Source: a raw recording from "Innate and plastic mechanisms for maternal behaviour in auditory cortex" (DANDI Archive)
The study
The authors image calcium in excitatory or inhibitory neurons of the auditory cortex of female mice while playing pure tones, recorded pup distress calls, and calls morphed to be faster or slower. They ask how much of the cortex's sensitivity to pup calls is innate, and how experience with pups and oxytocin shape it.

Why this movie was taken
It is one of many recordings made to measure how single cells respond to different sounds. Here pure tones in half-octave steps were played; sound times are not stored, so no brightening can be matched to a tone. The mouse is a C57BL/6 female whose experience with pups is not described. One grey panel shows in vivo two-photon imaging of a calcium indicator (type not recorded) in excitatory neurons; a cell brightens as calcium rises with firing. The clip is an arbitrary excerpt, raw frames 91-324 of 1450, 3.9 frames per second, 0 to 59.14 s in clip time. It is a running mean of 3 frames (0.8 s), lightly smoothed, at one fixed contrast, with no motion or bleaching correction; brief events are blurred in time. Scale is not recorded; the view may be rotated or mirrored. Nobody chose it for its content, so it may be uneventful.

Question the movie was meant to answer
Which excitatory neurons, if any, change in calcium while tones are played, when, and do they do so together or separately?

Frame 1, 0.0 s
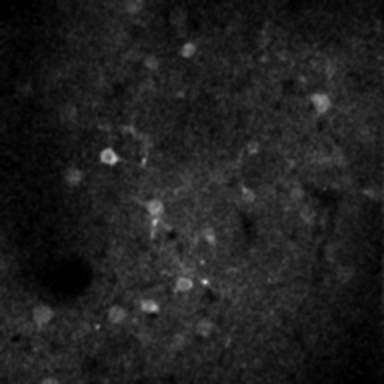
Excitatory neurons in the auditory cortex of a live mouse carry a calcium indicator here. Tone-driven input reaches these cells from the thalamus and from neighbouring cortical neurons; when it makes a cell fire, calcium enters through voltage-gated channels and the indicator brightens, then fades over a longer time as calcium is pumped out. In auditory cortex generally, each neuron prefers certain frequencies, neighbours can differ, and many respond unreliably, so half-octave tones may recruit scattered cells rather than the whole field.

About twenty cell bodies stand out from a dim haze of neuropil, the mesh of dendrites and axons between them. Several are rings with a darker centre, as expected when the indicator fills the cytoplasm but stays out of the nucleus; paler, evenly filled bodies may lie partly out of focus or have indicator in the nucleus. One central neuron shows short stretches of process, probably dendrites, leaving its soma. The large dark disc and smaller dark gaps are probably blood vessels, which hold no indicator.

The brightest cells are not necessarily firing: one frame cannot separate raised calcium from high indicator expression. This is a starting level, and only later rises and falls from it will reveal activity.

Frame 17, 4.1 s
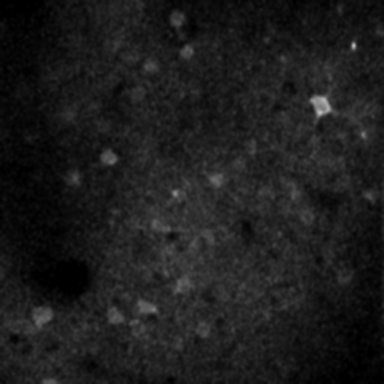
Excitatory neurons are firing in turn rather than as a block. The central neuron and its dendrites fade within about 1.3 s, while the bright ring-shaped neuron to its upper left peaks near 0.8 s and then declines slowly, as calcium is cleared and released from the indicator. The ring-shaped cell below centre is brightest at 1.3-2.0 s and drops by 2.8 s. A neuron above centre emerges with two short processes, stays raised to about 3.3 s, then dims. Finally, between 3.3 and 4.1 s, the upper-right neuron jumps in brightness and its dendrite stubs appear, probably from a burst of spikes.

Neuropil stays nearly even, which argues against a field-wide volley. Differing tuning could produce this staggered order, but so could spontaneous firing. A slight focus shift may add to the late dimming and shape changes, but hardly explains one cell's jump.

The first frame was therefore not a resting baseline: some cells were already active.

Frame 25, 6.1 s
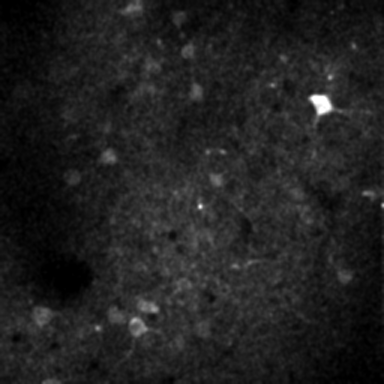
The upper-right neuron is still building up calcium, probably from a sustained burst of spikes. Its soma climbs steeply from 4.1 to 4.9 s, and its dendrites light up as far as several soma widths away, consistent with spikes back-propagating and opening dendritic calcium channels. The soma then stays at the display ceiling to 6.1 s, so continued firing cannot be told from slow decay, and its dim nuclear centre is masked.

A second neuron, a ring-shaped cell in the lower-left cluster, joins about a second later. It is barely visible at 4.9 s, stands out with two processes by 5.1 s, brightens to about 5.5 s, then eases. Its neighbours do not rise with it, so strong recruitment still looks sparse and staggered.

From about 5.4 s a weaker, shared activation appears. The neuropil brightens, by roughly a fifth over the upper-left quarter and less elsewhere, while a cell at the upper edge, one above centre and one at the right edge rise together and several process fragments and puncta light up. Neuropil calcium mostly sums many axons and dendrites (PMC5519560), so local input is probably increasing. A small focus shift may contribute, but the vessel gaps keep their sharpness.

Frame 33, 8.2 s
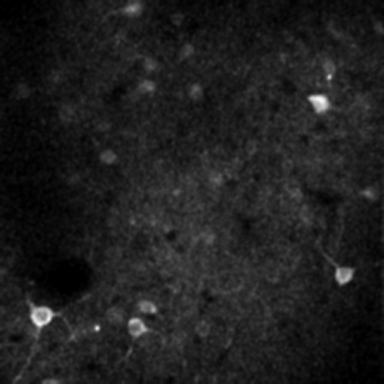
Three excitatory neurons raise their calcium almost together, the clearest joint firing so far. Between 7.4 and 7.9 s, the neuron beside the large vessel and one far across the field at lower right both jump. The ring-shaped cell in the lower-left cluster, which had faded by about 7.2 s, rises a second time. By 8.2 s the vessel-side neuron is still climbing and its dendrites have lit up on several sides, probably as back-propagating spikes open dendritic calcium channels.

The cells between them do not join, and the neuropil, which was brightest near 6.4 s, is falling back over the upper field. These neurons therefore probably share input, perhaps tone-driven or from spontaneous network activity, without a field-wide volley at that moment. Averaging over 0.8 s hides their exact order, and a small focus shift could sharpen some processes but hardly explains such large rises.

The upper-right neuron is now recovering: its soma leaves the display ceiling and its dendrites fade, as expected when firing slows and calcium is cleared.

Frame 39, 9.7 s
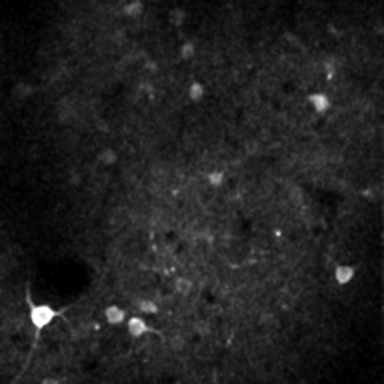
A second, later group of neurons joins. The cell between the vessel-side neuron and the lower-left ring-shaped cell, silent during the earlier joint rise, is faint until 9.0 s, begins to rise at 9.2 s and jumps by 9.5 s, probably from its own spike burst. A central neuron and one above it also brighten from about 9.2 s. Neighbours can therefore fire more than a second apart, which different tuning, delayed local input or spontaneous activity could each explain.

The vessel-side neuron keeps accumulating calcium, its soma filling to the display ceiling by about 8.7-9.0 s; its nuclear centre is faintly visible again at 9.7 s, suggesting that calcium has begun to fall. The upper-right neuron continues its slow recovery.

From 9.2 s, puncta, process fragments and a small ring-shaped cell appear while other dendrites and upper cells fade, so a slight focus shift probably contributes. It makes the weaker rises uncertain, but the silent neighbour's large jump is harder to explain that way.

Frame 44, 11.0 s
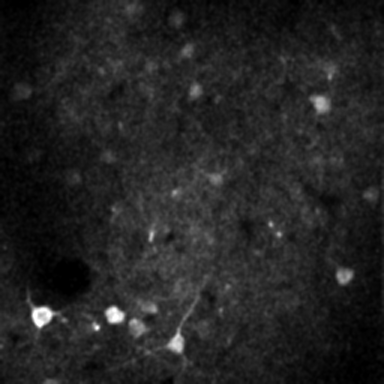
Two neighbouring excitatory neurons raise their calcium together while the cells beside them recover. Just beyond the lower-left cluster, a cell that was only a faint ring until 10.2 s begins to rise at 10.5 s and jumps by 10.8 s. Its triangular soma, long dendrite and thinner processes then stand out, a pyramidal-cell shape revealed probably as back-propagating spikes carry calcium entry into the dendrites. In step with it, the cluster cell that joined near 9.5 s, which had eased slightly, climbs again to near the display ceiling, probably from a second burst.

The ring-shaped neuron lying between these two instead loses its process and fades, so the whole cluster does not respond. The pair is not isolated, however: over the same half-second the neuropil brightens across the left half of the field, by up to about a fifth above the cluster, and only slightly on the right. A regional volley of input to axons and dendrites could have driven both cells. The vessel-side and lower-right neurons decline, their darker nuclear centres re-emerging as cytoplasmic calcium is cleared.

A small focus shift may sharpen some puncta and the new dendrite, but does not easily explain both somatic rises or so one-sided a neuropil change.

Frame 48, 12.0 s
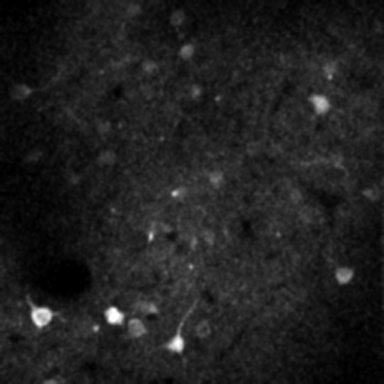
The pair that rose together is at the end of its burst and begins to diverge; no other soma clearly joins. The pyramidal cell gains a little more calcium up to about 11.3 s and then loses roughly a seventh by 12.0 s, while its thin lower processes nearly vanish and the far end of its long dendrite fades. Thin dendrites have more membrane per volume, so their pumps generally clear calcium faster than those of a soma; a focus shift could also remove them. The partner cell in the cluster stays near the display ceiling, so continued firing and slow decay remain indistinguishable, while the ring-shaped cell between them stays low.

The vessel-side neuron loses about a sixth of its signal over this second as calcium is cleared; the upper-right and lower-right neurons change little.

The neuropil of the left half falls back almost to its earlier level, as expected if the volley that accompanied the pair has ended. A central punctum doubles by 11.8 s, probably calcium in a thin process, while paired puncta fade. A pale ring with a dark nucleus that sharpens beside the pyramidal cell keeps nearly the same total signal, which fits a small shift of the tissue better than new firing.

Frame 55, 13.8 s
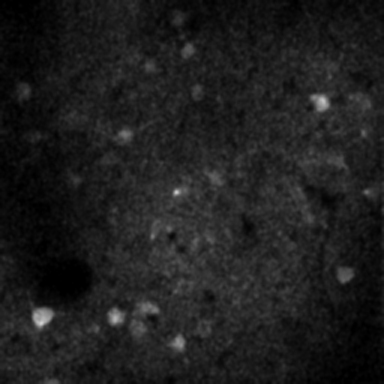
Both cells of the pair are now recovering, but not in step. The pyramidal cell has already lost about a third of its peak signal by 12.5 s, its long dendrite fading and disappearing by 13.3 s, while the cluster cell still sits near the display ceiling. Only then does the cluster cell fall, to less than half by 13.8 s, so its firing probably lasted about a second longer before pumps could lower cytoplasmic calcium. The lower-right neuron also declines, while the upper-right one stays raised.

A focus shift, mostly between 12.8 and 13.3 s, exaggerates this recovery: the vessel-side neuron changes from a crisp ring with processes to an evenly filled body, and several other somata change outline at once. Decay rates across that step are therefore unreliable.

A dendrite-like process at right brightens from 12.3 to 12.8 s, then fades, and the neuropil at the right edge brightens briefly with it while the left half does not, so local activity there is plausible. Around 13.3 s a soma left of centre and above the vessel emerges with a faint process, and a cell capping the cluster brightens. Either could be newly firing, but arrival with the shift makes this uncertain.

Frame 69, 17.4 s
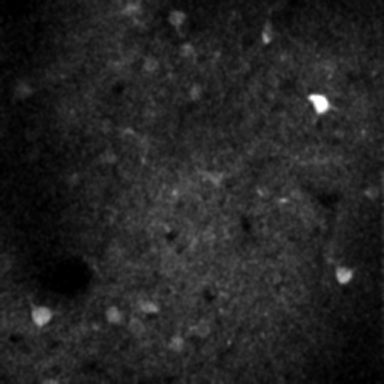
The upper-right neuron fires a second strong burst about ten seconds after its first, while the cluster pair keeps recovering. Its soma jumps between 13.8 and 14.3 s and its dendrites light up again, as expected if back-propagating spikes open dendritic calcium channels. By 15.1 s the soma is at the display ceiling, masking the nuclear centre. The dendrites shorten to stubs by 16.1 s, probably from faster clearance in thin processes, perhaps with some focus drift.

The lower-right neuron joins about a second later, rising from about 14.8 s to a first peak at 15.6 s; it dips near 16.4 s, when the tissue shifts slightly, and is high again by 16.9 s. A cell near the upper edge appears by 16.9 s with a long process that is largely gone by 17.4 s, probably a brief burst.

These onsets are staggered, but from about 16.6 s the neuropil starts to brighten in every part of the field and is up by roughly a fifth at 17.4 s. Many axons and dendrites are therefore probably becoming active together, in what looks like the start of a field-wide volley.

The soma that emerged left of centre at 13.3 s is dimmer by 14.3 s and shows as a hollow ring at 15.1 s. Its changing outline suggests that focus contributes to its appearance.

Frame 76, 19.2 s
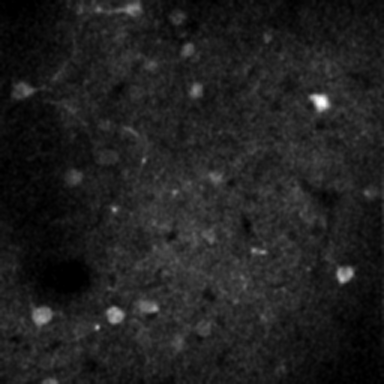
A field-wide volley passes through the imaged patch. The neuropil, already rising at 17.4 s, peaks at 17.7-17.9 s about a quarter above its level at 16 s, in every quarter of the field and most strongly at upper left, and has lost most of that rise by 18.7 s. It was probably a burst of shared input and local firing summed over many axons and dendrites. The vessel-side soma, bright throughout, does not brighten with it, so a change in illumination is unlikely; refocusing explains it poorly because the vessel gaps and the grain of the neuropil keep their pattern.

Somata join unevenly. In the lower-left cluster, the cell nearest the vessel-side neuron roughly doubles by 17.9 s and stays raised, and its neighbour rises modestly. A cell above centre, one at the upper edge, a central one and one at left rise within about a second. The far-left neuron follows from 18.4 s, still climbing at 19.2 s with its process lit. A punctum near the cluster peaks around 18.2 s and fades, possibly a thin process of the cluster cell clearing calcium faster.

The upper-right neuron is recovering, so even a broad volley does not recruit every cell. Small focus changes may sharpen some late fragments.

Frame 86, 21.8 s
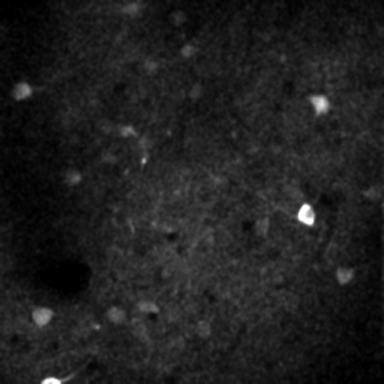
Two widely separated excitatory neurons begin bursts together, repeating the sparse, joint recruitment seen near 8 s. The right-hand neuron, indistinguishable from neuropil at 20.5 s, is a clear ring by 21.0 s and reaches the display ceiling around its nucleus by 21.2-21.8 s. Over the same interval a soma at the lower edge rises steeply and its process lights up, probably as spikes back-propagate. No cells between them follow, so shared input or chance coincidence are both possible. One cell's jump from invisibility beside steady neighbours argues for calcium entry rather than refocusing.

About a second earlier, a smaller ring-shaped cell nearby emerges at 20.0 s, then dims by 21.8 s: either a weak burst or partly a focus change.

The cluster and lower-right neurons recover, while the far-left cell loses its processes by about 20.5 s, perhaps with focus drift. The punctum near the cluster brightens again at 19.7-20.5 s while the cluster soma falls, weakening my suggestion that it belongs to that cell.

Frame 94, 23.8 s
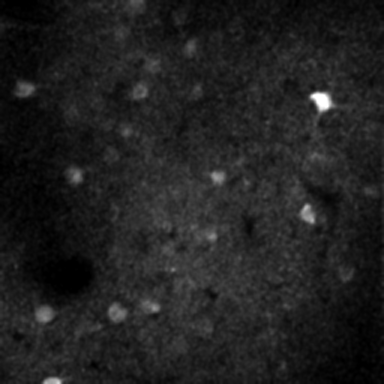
The upper-right excitatory neuron starts a third strong burst, about nine to ten seconds after its second. Its soma creeps up from about 22.0 s, then jumps between 23.0 and 23.8 s to the display ceiling, and a thin dendrite reappears below it, consistent with renewed spiking. The spacing resembles that between its first two bursts, so a recurring tone or a slow intrinsic rhythm could be driving it, but three bursts without sound times cannot decide.

The pair that burst together is now recovering together. The right-hand neuron leaves the ceiling around 22.5 s and loses about half its signal by 23.8 s, and the lower-edge soma dims as its process disappears, so calcium is being cleared after bursts that were probably brief.

Weaker cells join from about 22 s. The soma left of centre with the branched neurite peaks at 22.3 s and fades, a dim upper-left cell rises briefly near 23.0 s, and a central soma, with a fainter one below it, strengthens to 23.8 s. The brain shifts sideways by about a tenth of a soma width at 23.3-23.8 s, which may change some thin neurites, but cannot produce the slower somatic rises or the pair's steady fall.

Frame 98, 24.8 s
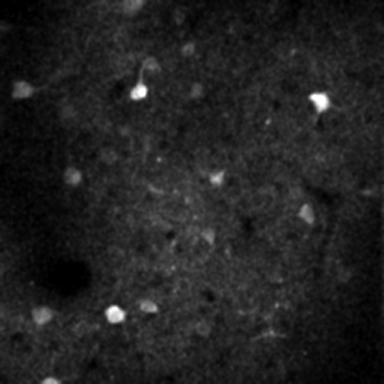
Two more excitatory neurons join within about a second of the upper-right cell's third burst, as part of a regional activation. A neuron in the upper left, only a dim ring at 23.8 s, brightens by 24.1 s and is near the display ceiling by 24.6 s. Its process lights up from the start, probably a dendrite invaded by back-propagating spikes; it curves to a paler soma that barely brightens, so it may simply pass that cell. The cluster cell that fired near 17.9 s climbs most clearly from 24.3 s and fills in by 24.8 s, and its immediate neighbour rises by about half at the same time.

The neuropil brightens too, by nearly a fifth around the upper-left neuron at 24.3-24.6 s but only a few per cent in the lower half, and the central soma gains further. Shared input centred on the upper left, rather than independent firing, therefore looks more likely, although the exact delays are blurred. Its uneven spread argues against a change in illumination.

The upper-right soma stays near the ceiling, so its continued firing cannot be judged. From 24.3 s, central fragments, a branched process at lower right and the far-left cell's neurite sharpen together; the volley or a small focus shift could each reveal them.

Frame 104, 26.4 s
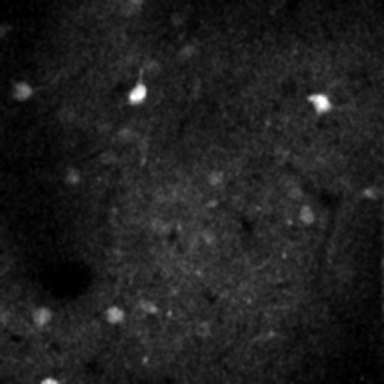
The loosely joint group is now separating, because its members recover at different rates. The cluster cell starts to lose calcium almost at once, dimming steadily from 25.1 s, so its burst was probably brief and pumps are already clearing the cytoplasm. The upper-left neuron stays near the display ceiling to 26.4 s, which suggests a longer or stronger burst, although saturation hides whether it still fires. The upper-right soma also remains very bright, but the dendrite below it has gone, as expected if thin processes clear first.

The lower-edge neuron, which had been recovering since its burst near 21 s, brightens again by nearly half between 24.8 and 25.6 s with only a faint process, perhaps a short burst. The central soma fades, with its largest drop between 26.1 and 26.4 s. The cluster cells, a soma at left and the lower-edge soma all drop in that same step, and the curved end of the upper-left process is lost, so a small focus shift probably contributes. A small cell at the right edge rises at the same moment; firing or that shift could explain it. The cluster cell's decline began earlier and is more secure.

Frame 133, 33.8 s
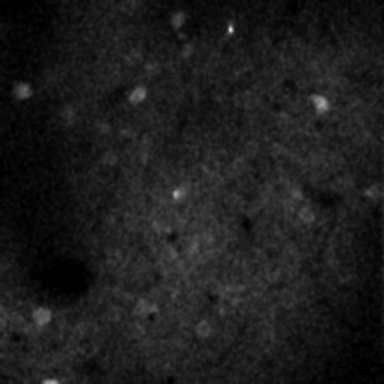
Most excitatory neurons are recovering, with one clear exception. The lower-edge neuron fires again: its soma returns to the display ceiling between 26.9 and 27.6 s and its process lights up briefly, probably from back-propagating spikes, before both fade over the next seconds. A dimmer neuron at the upper edge also rises near 27.5 s and again to about 31.5 s, a slower and weaker activation.

The upper-left neuron holds near the ceiling to about 27.6 s, then fades steadily over the next six seconds and loses its process by about 30 s, so its firing has probably slowed enough for calcium clearance to dominate. The upper-right soma declines gradually too, and the cluster cell sinks almost into the neuropil by about 29-30 s, fitting its briefer burst. The upper-right cell shows no fourth burst by 33.8 s, almost eleven seconds after its third began. This weakens, without excluding, the recurring rhythm I suggested.

Between 31.2 and 32.5 s a central punctum appears and one near the upper edge, faintly present earlier, strengthens. Each could be a dendrite crossing the imaging plane as its cell fires. The central one dims by 33.8 s beside a pale halo, perhaps part of its soma, but a focus shift remains possible. Neuropil stays even, so there is no field-wide volley.

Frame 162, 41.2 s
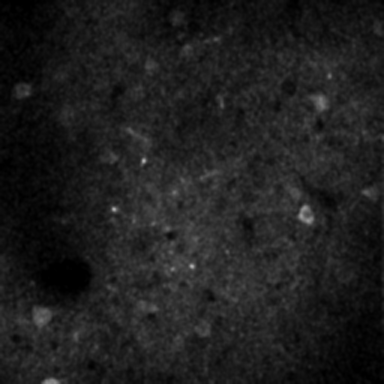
One excitatory neuron breaks a mostly quiet spell. A right-hand cell beside a dark gap, only a faint ring until 38.7 s, brightens strongly by 39.9 s, peaks near 40.5 s and is still raised at 41.2 s, probably after a burst of spikes. Its nucleus remains dark, as expected if the indicator is kept to the cytoplasm. The adjacent soma becomes only slightly clearer, so refocusing may help but hardly explains the larger rise. No other soma clearly joins, so this burst looks solitary.

Two seconds earlier the neuropil brightens by about a tenth over the whole field, peaking near 37.7 s and gone by 39 s, with only a weak rise in the central soma. Many fine processes probably received a brief shared input that brought few cells in this plane to strong firing.

Elsewhere, clearance dominates: the upper-left neuron sinks into the neuropil by about 38.7 s, and the upper-right one keeps dimming. It has missed the times at which an unbroken nine-to-ten-second rhythm would have made it fire.

A branched central process appears at 36.4 s and is gone by 37.4 s, while puncta come and go. These could be brief dendritic or axonal calcium signals, but small focus shifts could equally carry thin processes through the plane, especially as several fragments emerge together at 41.2 s.

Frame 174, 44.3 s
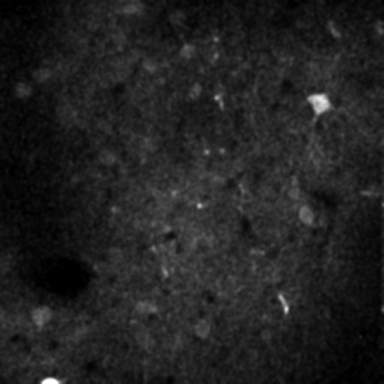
Two widely separated excitatory neurons start new bursts about 2.5 s apart, around a broad rise in the neuropil. The lower-edge soma is already rising at 41.2 s and reaches the display ceiling by 41.7 s, with its long process lit, probably by back-propagating spikes. That process shortens by 42.8-43.3 s while the soma stays saturated, consistent with faster clearance in thin branches.

From about 42 s the neuropil brightens over the whole field, reaching 12-18% above its level at 40 s by 43 s and holding to 44.3 s. A cell above centre and many puncta and short processes light up with it, and the right-hand cell, which had been recovering, rises again by about half at 42.5-43.0 s. Shared input to many fine processes is the likely cause; a small tissue shift near 43.5 s may cause the right-hand cell's abrupt fall afterwards.

The upper-right neuron then jumps between 43.8 and 44.3 s, its dendrite reappearing below. This fourth burst comes about 21 s after its third, roughly twice the earlier spacing, so a recurring input with one missed response is possible, as is irregular firing. A bright process at lower right appears at the same moment, either an active dendrite or one brought into focus.

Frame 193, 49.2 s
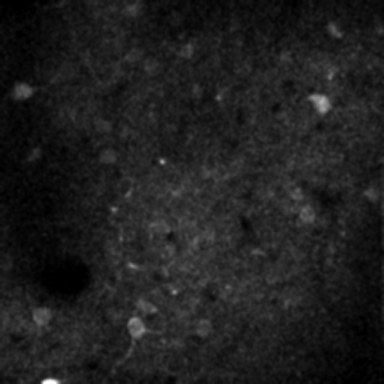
A ring-shaped excitatory neuron beside the lower-left cluster starts a new burst, probably the cell that fired near 5 and 8 s. It is barely distinguishable at 48.4 s, but by 49.2 s its cytoplasm is bright around a darker nucleus and two processes are visible, probably dendrites carrying back-propagated spikes. The neighbouring somata barely change, so calcium entry explains this better than refocusing. The far-left soma roughly doubles from about 47.6 to 48.6 s with a faint process and then stays raised, so it too has probably fired.

Shortly before, near 47.3 s, the neuropil brightens by about 5-13% across the field and fades within a second. Beaded central puncta appear with it and are gone by 48.4 s, so they may be axons or dendrites carrying the same brief input.

The upper-right neuron declines after its fourth burst, its lower dendrite fading before the soma. The lower-edge soma remains at the ceiling only in its centre, and that core shrinks by about half, so calcium clearance has begun. The lower-right process peaks around 45.1 s and fades in place over several seconds, which favours a calcium transient, although drift could contribute.

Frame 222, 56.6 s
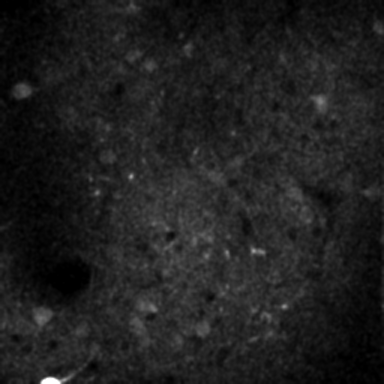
The ring-shaped neuron beside the cluster fires in two steps, then recovers. Its lower process has almost gone by 50.4 s, but by 51.7 s its cytoplasm is brighter than before and both processes are lit again, probably by a second burst of back-propagating spikes; its neighbours barely change, so refocusing is a weaker explanation. The processes fade by 52.7 s, ahead of the soma, which is faint by 55.3 s as calcium is cleared.

The lower-edge neuron drops below the display ceiling by about 52 s, then at 56.6 s is saturated again with a long process lit, most likely a new burst. Its clear bursts began near 21, 27, 41 and 56 s, spaced about 6, 14 and 15 s, so they show no fixed rhythm. The upper-right neuron keeps declining, with no fifth burst.

Isolated puncta come and go between frames, and fragments at lower right emerge at 56.6 s as the ring-shaped cell's outline blurs, so focus drift probably contributes. The neuropil changes by only a few per cent, so no field-wide volley appears.

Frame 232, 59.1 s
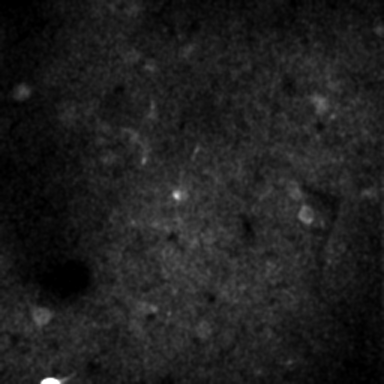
A right-hand excitatory neuron beside the dark gap starts a new burst, probably the cell that fired near 40 s. Its soma is a faint ring at 57.3 s, jumps by 57.9 s, is brightest around 58.4 s and eases by 59.1 s, while the soma next to it changes little, so calcium entry explains this better than refocusing. A short process above them lights up by 57.1-57.3 s, before the soma, so it may belong to another cell. The neuropil rises by only about 4-9% near 58.2 s, with several puncta. The lower-edge soma stays saturated as its process shortens from about 58.4 s, again fitting faster clearance in thin branches.

A central spot with a pale halo appears only at 59.1 s, resembling the one near 32-34 s. A calcium rise is plausible, but several puncta and upper-left neurites fade in the same step, so focus drift may contribute.

The clip ends as it mostly ran: single neurons or small groups fire strongly, some repeatedly, against brief neuropil surges, of which that near 17.7 s was the largest and clearly field-wide. Without sound times, tone responses and spontaneous activity cannot be separated.

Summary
Excitatory neurons in the auditory cortex receive sound-driven input from the thalamus and from other cortical cells. When a cell spikes, calcium enters and the indicator brightens; pumps then clear the calcium over seconds. Here a few neurons fired strongly against a neuropil that surged briefly several times. The upper-right neuron burst near 4, 14, 23 and 44 s. The vessel-side, lower-right and a lower-left cluster cell rose almost together at 7.4-7.9 s; another cluster cell and a pyramidal cell rose at 10.5-11 s, with the left-hand neuropil. Near 17.7 s the neuropil brightened over the whole field by about a quarter and several somata joined. A right-hand and a lower-edge neuron began together near 21 s, and an upper-left neuron and a cluster cell followed the upper-right one at 24 s, again with regional neuropil. Apart from a second lower-edge burst near 27 s, recovery dominated from about 26 to 38 s. Later bursts included the right-hand cell (39 and 58 s), the lower-edge cell (41 and 56 s) and a cluster cell (49-51 s). Dendrites often lit with the soma, probably through back-propagating spikes, and faded first. Small focus and sideways shifts blurred weaker events.

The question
The movie answers this partly. About ten excitatory neurons show large calcium rises, at the times above, others show smaller ones, and many visible somata change little. Most large bursts are separate or in small, sometimes distant groups that begin within about a second. There is also a shared component: the neuropil rose across the field near 6, 17.7, 38 and 43 s, and mainly on the left or upper left near 11 and 24 s. The 11.0 s frame shows the pyramidal cell and its cluster partner raised together with a darker cell between them; 21.8 s shows the distant right-hand and lower-edge pair; 33.8 s shows a field mostly in recovery. Which rises were tone responses cannot be answered without sound times. Saturation hides some burst durations, the running mean blurs order, and focus shifts make weak rises uncertain.

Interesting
1. The neuropil surge at 17.7 s lasted about two seconds and covered every quarter of the field, while the bright vessel-side soma did not brighten, so a change in illumination is unlikely. Neuropil calcium mostly sums axons and dendrites (PMC5519560), so this is probably a shared volley; a tone, spontaneous network activity or the mouse's state could have caused it. Confidence in the surge is high, in its cause low. Align it to tone times and to recorded movement.

2. The right-hand and lower-edge neurons may be repeat partners: both rose near 21 s, then near 39 and 41 s, then near 58 and 56 s. Similar tuning or shared input could explain this, as could chance; the order varies, the pair was picked from many, and the lower-edge cell also fired near 27 s alone, so confidence is low. Correlate their traces across all 1450 frames, with tone times and in silence.

3. The upper-right neuron's bursts were spaced about 10, 9 and 21 s. A recurring input with one missed response, or irregular firing, would fit. The bursts are secure; the rhythm is weak. Test by aligning to tones and comparing with shuffled burst times.

4. A central spot recurred at nearly the same place, near 12, 32 and 59 s and more weakly at 44 s, sometimes with a pale halo. It could be an active dendrite crossing the plane beside a soma, or a structure revealed by focus drift. Confidence is low. Fast multi-plane imaging with motion correction would separate these.

